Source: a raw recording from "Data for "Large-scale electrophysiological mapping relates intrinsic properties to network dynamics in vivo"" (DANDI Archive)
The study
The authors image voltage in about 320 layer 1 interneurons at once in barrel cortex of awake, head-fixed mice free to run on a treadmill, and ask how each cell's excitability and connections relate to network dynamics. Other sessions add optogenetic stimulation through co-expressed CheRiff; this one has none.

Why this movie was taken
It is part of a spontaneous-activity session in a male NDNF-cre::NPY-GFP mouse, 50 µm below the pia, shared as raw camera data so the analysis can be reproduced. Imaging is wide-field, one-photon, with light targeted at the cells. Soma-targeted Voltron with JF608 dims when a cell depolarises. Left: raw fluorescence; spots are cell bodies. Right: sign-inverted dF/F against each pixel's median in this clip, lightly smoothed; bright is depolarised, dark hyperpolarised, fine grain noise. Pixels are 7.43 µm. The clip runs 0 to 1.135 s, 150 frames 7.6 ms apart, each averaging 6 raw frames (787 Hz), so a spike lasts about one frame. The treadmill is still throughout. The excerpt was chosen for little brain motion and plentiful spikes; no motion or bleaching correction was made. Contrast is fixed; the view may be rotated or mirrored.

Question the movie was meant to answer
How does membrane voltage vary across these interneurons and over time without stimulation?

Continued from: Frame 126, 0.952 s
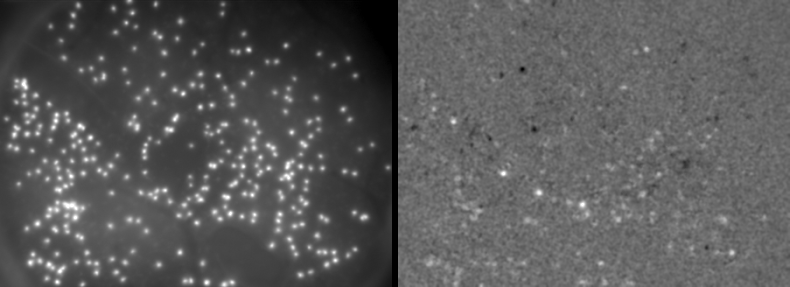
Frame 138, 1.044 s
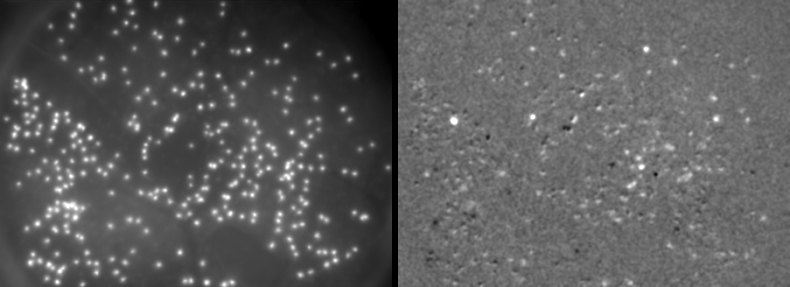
The right-central interneurons move from the end of the fifth hyperpolarisation into a depolarisation that becomes broad. The core's faint darkness clears by about 0.967 s, scattered somata rise by 0.998 s, and from 1.028 to 1.044 s the right-central, upper-right and upper-central cells rise together, with lower-right and left cells following weakly. At 1.044 s this is the most widespread depolarisation so far, beyond what slow bleaching would add in so short a time. Renewed excitatory drive is probably reaching most of the field. Before it, a small upper-central group above the cell-poor zone ran opposite, hyperpolarising at 0.983 s and mostly recovering by 1.028 s, so local inputs persist within the wider swings.

Private voltage is prominent. One right-central cell brightens at 0.998 s, weakens at 1.013 s, then stays bright at 1.028 and 1.044 s. A neighbour about 0.13 mm away, the cell with two earlier private hyperpolarisations, sinks again from 1.028 s, so shared drive or coupling does not override its own inhibition or potassium conductance. The left-hand plateau cell brightens at 0.952, 0.983 and 1.028 s and most strongly at 1.036 to 1.044 s, suggesting repeated spikes or bursts. Two upper-field neighbours on the right are repeatedly depolarised, perhaps through common input. Motion edges, especially at 0.983 to 0.998 s and 1.028 to 1.044 s, make weaker changes uncertain.

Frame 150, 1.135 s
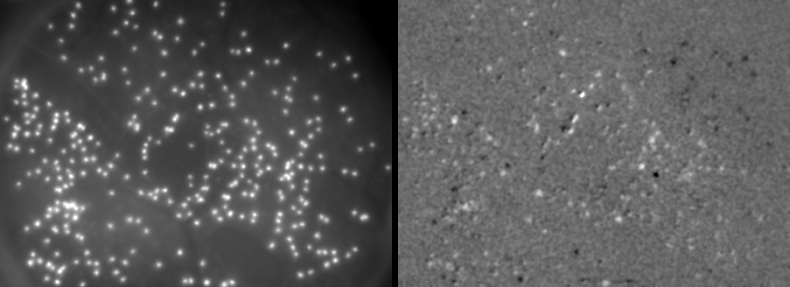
The upper-right interneurons begin another regional hyperpolarisation just as the clip ends. A few outer somata dip at 1.105 s, and by 1.135 s about a dozen have fallen, much where the fifth lull began. Upper-central cells run opposite, peaking in depolarisation at about 1.105 s. The right-central cluster does not follow: its depolarisation fades by 1.074 s, its lower side dips weakly around 1.089 to 1.105 s, and its upper part is modestly depolarised again by 1.135 s. Local withdrawal of excitation or GABA release fits better than global drive.

One right-central cell stays strongly hyperpolarised for all of these 90 ms, its third such episode, so its inhibition or potassium conductance is both sustained and recurrent. Its bright neighbour flares at about 1.051, 1.074, 1.105 and 1.128 s with weaker moments between, suggesting repeated spikes or bursts some 20 to 30 ms apart. The two upper-field cells I thought might share input fade within about 10 ms of each other, by 1.074 s, while a third farther out stays depolarised to 1.089 s. The lower-left cell that flared twice before does so again from 1.059 to 1.089 s, too long for one spike, so it too repeats a brief plateau or burst. The left-hand plateau cell is bright to 1.089 s and again from 1.120 s. Motion edges blur weaker changes at 1.089 and 1.135 s.

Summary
Layer 1 interneurons, probably mostly NDNF cells, are known to inhibit distal pyramidal dendrites (PMC6226614), and many layer 1 interneurons are coupled by gap junctions, though weakly (PMC4987578). Here their voltage moved in regional waves of hyperpolarisation and recovery, with private events on top. A broad lull at 0 to 0.05 s moved down the field and released unevenly. The right-central cells sank again at about 0.21 s and 0.33 s. The fourth lull was the largest: it began at about 0.57 s in the right-central and upper-right fields together, crossed the middle and reached the left groups by 0.70 s, its onset moving at about 20 mm/s. The right-central cells recovered from 0.716 s, the left about 20 ms later and the lower left about 45 ms later, leaving lower left and right in opposite states at 0.747 s. A smaller fifth lull moved inward from the upper right (0.876 to 0.95 s), and another was starting there at 1.135 s. Depolarisations between lulls were mostly modest and patchy, broadest at about 1.04 s. Changing excitatory drive and GABAergic inhibition probably combine to cause this.

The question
The movie answers partly. Without stimulation, voltage varies on three levels: a slow component shared by dozens of cells, differences in timing between regions, and private events. The 0.000, 0.320 and 0.609 s frames show shared hyperpolarisation with different extents, and 0.747 s shows lower left and right in opposite states. Shared voltage gates output: the authors' inferred spikes number only 4 to 6 per 50 ms at the quietest times in the first four lulls and 38 to 47 in the depolarised phases, about 1.6 spikes per cell per second overall. Some cells keep a private pattern. One left-hand cell was hyperpolarised from about 0.18 to 0.43 s, then repeatedly held depolarised plateaus. Single-frame brightening, as at 0.754 s, is probably a spike. Millivolts, causes and lasting differences in excitability are beyond this 1.1 s clip: each cell is compared only with its own median, bleaching probably raises apparent voltage late in the clip, and motion hides small changes.

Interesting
1. The fourth lull built slowly and ended quickly in the inner and upper-central cells, falling over 70 to 110 ms and rising in about 20 ms. The upper-right cells, first to sink, did not show this, and the third lull took about 40 ms each way. Returning excitation may cut inhibition short in some places. The asymmetry is clear for one event, its cause uncertain. Imaging glutamate or GABA sensors with voltage, or recording synaptic currents in single cells, would test it.

2. The fourth and fifth lulls both started on the right side, and the sixth began in the upper right too, but the first moved downward and the second largely spared the upper right. One input source may recur without setting every path. I am fairly sure of the fourth lull's lag and direction, less of a fixed origin. Mapping delays over many lulls, with surface field recordings and thalamic or cortical silencing, would test this.

3. One right-central cell was privately hyperpolarised three times, at 0.107 to 0.198 s, 0.762 to 0.800 s and from 1.028 s to the end, and was depolarised at 0.21 s while its neighbours were low. During the third episode a cell about 0.13 mm away flared every 20 to 30 ms. The neighbour might inhibit it, or it may have its own potassium conductance or input; the first two episodes came without such flaring, so a connection is speculative. Spike-triggered averages over the full session, then single-cell stimulation with and without GABA blockers, would separate these.

